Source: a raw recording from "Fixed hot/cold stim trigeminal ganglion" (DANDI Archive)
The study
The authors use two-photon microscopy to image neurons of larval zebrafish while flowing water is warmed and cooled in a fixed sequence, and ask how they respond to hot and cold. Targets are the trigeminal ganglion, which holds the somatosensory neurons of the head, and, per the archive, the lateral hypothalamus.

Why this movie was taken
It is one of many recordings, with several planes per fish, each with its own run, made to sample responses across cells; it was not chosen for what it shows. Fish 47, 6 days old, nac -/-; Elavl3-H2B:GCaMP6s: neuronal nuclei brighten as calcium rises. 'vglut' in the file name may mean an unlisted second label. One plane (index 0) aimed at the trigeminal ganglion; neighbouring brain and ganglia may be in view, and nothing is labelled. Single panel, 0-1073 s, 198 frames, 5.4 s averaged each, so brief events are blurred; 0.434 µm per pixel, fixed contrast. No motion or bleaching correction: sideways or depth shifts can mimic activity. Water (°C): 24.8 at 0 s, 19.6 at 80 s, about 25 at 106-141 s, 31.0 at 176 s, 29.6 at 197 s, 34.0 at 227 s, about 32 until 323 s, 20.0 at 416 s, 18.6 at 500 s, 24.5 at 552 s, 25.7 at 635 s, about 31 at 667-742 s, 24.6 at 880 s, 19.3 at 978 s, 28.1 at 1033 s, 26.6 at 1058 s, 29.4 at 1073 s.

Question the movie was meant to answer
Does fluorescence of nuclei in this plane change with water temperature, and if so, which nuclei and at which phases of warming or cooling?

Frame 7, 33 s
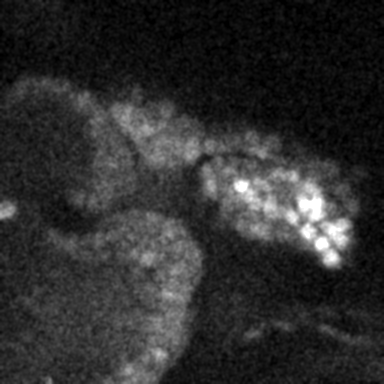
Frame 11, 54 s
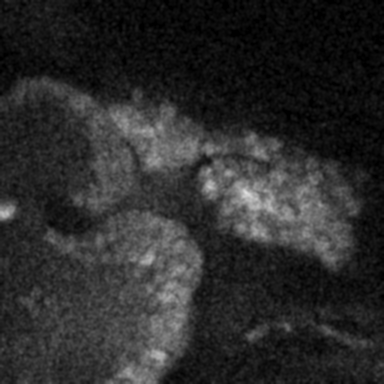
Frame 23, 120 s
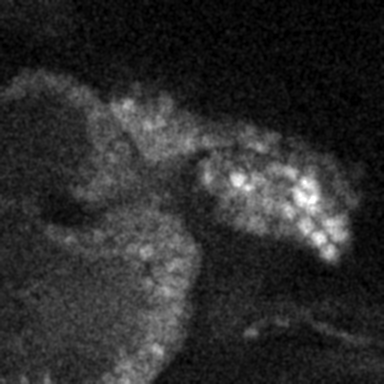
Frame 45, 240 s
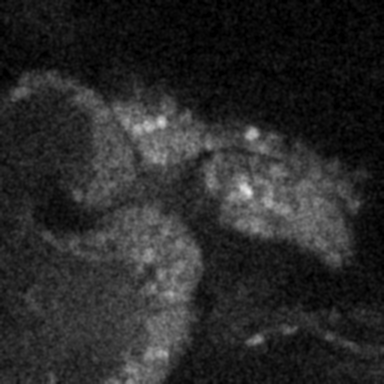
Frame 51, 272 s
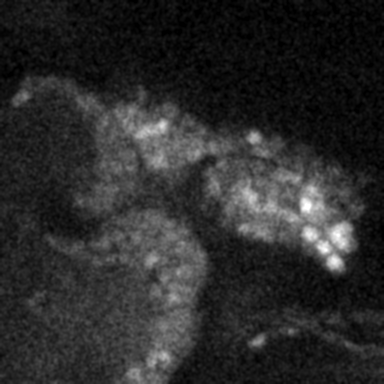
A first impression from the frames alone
A spatially compact ganglion ensemble fires in all-together bursts that are gated by warmth but not timed by it. Frames show about ten contiguous nuclei going from dim to among the brightest in the field in one sample (33, 120, 153, 272, 648, 708, 1008, 1024 s) and returning to dim within one to a few samples, while neighbours, brain margin and rim hold steady. The notes count 19 of 20 bursts at 24.5 °C or above, with long silences in the two later cold periods. Bursts occur during cooling (33 s), steady warmth (272, 708 s) and rewarming (1008, 1024 s), so no thermal phase triggers them. Sensory neurons have no well-known recurrent coupling, so such synchrony suggests a common peripheral event. Inference: warmth raises the rate of spontaneous movement and these cells report self-touch or, if they belong to a lateral line ganglion, self-generated flow. Alternatives are an efferent or corollary input, or electrical coupling. If real, a 'thermal' screen of this ganglion would label movement-driven cells as heat cells.

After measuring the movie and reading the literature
Head sensory cells flash together, often with jolts
In one young zebrafish, a fixed set of about ten head sensory nuclei repeatedly flashed together, more often in warm water, and the flashes tended to coincide with tiny jolts of the nearby brain, which hints that the cells respond around the fish's own movements rather than to temperature, although movement itself was not recorded.

What cannot be tested comes first: no behaviour was recorded, no ganglion is labelled, and 5.4 s frames cannot say whether cells or movement came first.

The observation itself is sound. A fixed set of about ten nuclei, at and near the ganglion tip farthest from the brain, goes together from dim to among the brightest cells. With nuclei chosen without the burst list, 5-7 of 8 were active at all 15 strict onsets. Other structures stay steady, and no bright resting cells that could slide into view were seen in the planes opened. Averaging 13 raw frames may hide short delays, so 'together' means within 5.4 s; it cannot make the same cells brighten.

Bursts prefer warm water. None of 19 onsets in this run, and 2 of 36 across three planes of the fish, came below 24 °C, where 11 would be expected. Yet plane 3 has bursts at about 21-22 °C, fish 48 has one at 19.8 °C, and planes 2 and 3 alone are not significant. This is a bias rather than a gate. 'Not timed by warmth' is fair: onsets occur in cooling, plateau and warming.

Did the fish move? I measured displacement of the brain alone. In fish 47, 31 of 36 bursts exceed the warm non-burst median and 15 of 36 the 90th percentile, where about 4 are expected. The excess survives comparison with nearby frames and with steady temperature in all three planes. The jolt, about 0.24 µm, is too small to fake the signal. But the link is partial: 32 of the 45 largest jolts have no burst in that frame, hindbrain-only registration fails in plane 3, and fish 48 does not support it once regions are separated or temperature is held steady. No comparable ensemble was detected in fish 42 or plane 5.

My reading for this one fish is that mechanosensory afferents are co-activated around brief movements, which warmth makes commoner (about 60%). Sustained hot and cold nuclei lie mainly elsewhere, which fits a separate class without proving it. True reafference, efferent drive, an outside stimulus that also makes the fish flinch, and warmth-dependent bursting unrelated to movement all remain open. Paralysis with motor nerve recording would decide.

The record says nothing of this and no paper was found. The nearest paper opened, PMC10423815, reports strong spontaneous trigeminal transients of unclear source. What may be new is the fixed co-active set, its warm bias and its coincidence with jolts, in one animal: a lead, and a caution for thermal screens.

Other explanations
1. Efferent or corollary drive with motor commands, without sensory feedback (about 15%). For: synchronous and motor-linked; PMC10423815 raises efferent input for spontaneous trigeminal transients. Against: published lateral line efferent action in fictive swimming is suppressive (PMC6947483). Not separable here.
2. An outside stimulus (flow pulse, bubble, contact) excites the cells and also makes the fish flinch or shifts the preparation (about 18%). For: same synchrony and jolt; water is flowing. Against: irregular recurrence at steady temperature. Not excluded, since 5.4 s frames give no order.
3. Temperature-dependent bursting unrelated to movement, including thermal response, intrinsic pattern or electrical coupling (about 20%). For: rate rises with temperature; many bursts lack a large jolt; fish 48 shows synchrony without a robust jolt. Against: no common temperature or dT/dt, cold bursts in plane 3 and fish 48, and the displacement excess at steady temperature in fish 47.
4. Focus or registration artefact (<3%). Against: other structures steady, no matching bright resting cells in the planes opened, 0.24 µm jolt against 100-300% changes.

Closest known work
Nearest: PMC10423815 (opened), larval zebrafish trigeminal and anterior lateral line calcium imaging. Same: strong spontaneous calcium transients in many trigeminal recordings; the authors call source and function unclear and suggest intrinsic pattern or efferent input. Left as new, in the passages read: a spatially fixed co-active set, a warm bias in rate, and coincidence with brain displacement, in one fish.
PMC5499942 (opened in passages): mechanosensory feedback enhances zebrafish locomotion; isl2b silencing covers trigeminal ganglia. Differs: spinal circuits and kinematics, not ganglion imaging.
PMC6947483 (opened in passages): efferents copy the motor signal and suppress lateral line hair cells. Differs: opposite sign, posterior lateral line.
PMC4569702 (abstract only): efferent bursts in swimming Xenopus. Differs: efferents, not afferent somata.
Odstrcil et al. 2022 (reference seen in PMC10423815; not opened): a lead only.

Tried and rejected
Depth or focus shift as the source of brightening (rejected). Image blur as a movement proxy (about 1% change, p=0.045, too weak). Heating drift as the source of the displacement excess (rejected for fish 47 by steady-temperature comparison). Strict warm gate (rejected: two cold bursts in plane 3, one in fish 48). Contiguity as a general feature (rejected: separate co-active nuclei in plane 3; about 26 µm apart in fish 48). Movement link in fish 48 (not supported: AUC 0.58, p=0.18; jitter p=0.002 with the whole region, but 0.65 and 0.86 with its two halves). Fish 48 with a mixed ROI gave 8 onsets, none cold; the nuclei alone gave 11, one cold, which is reported. Detector thresholds give 15-19 bursts in the main movie.

Could processing produce it? Averaging 13 raw frames can make sequential firing within 5.4 s look simultaneous and hides order and movement blur; it cannot create selective brightening of the same nuclei. Fixed contrast clips peaks. The single plane is not a projection, though the three planes were recorded one after another, so they are separate runs of one animal.

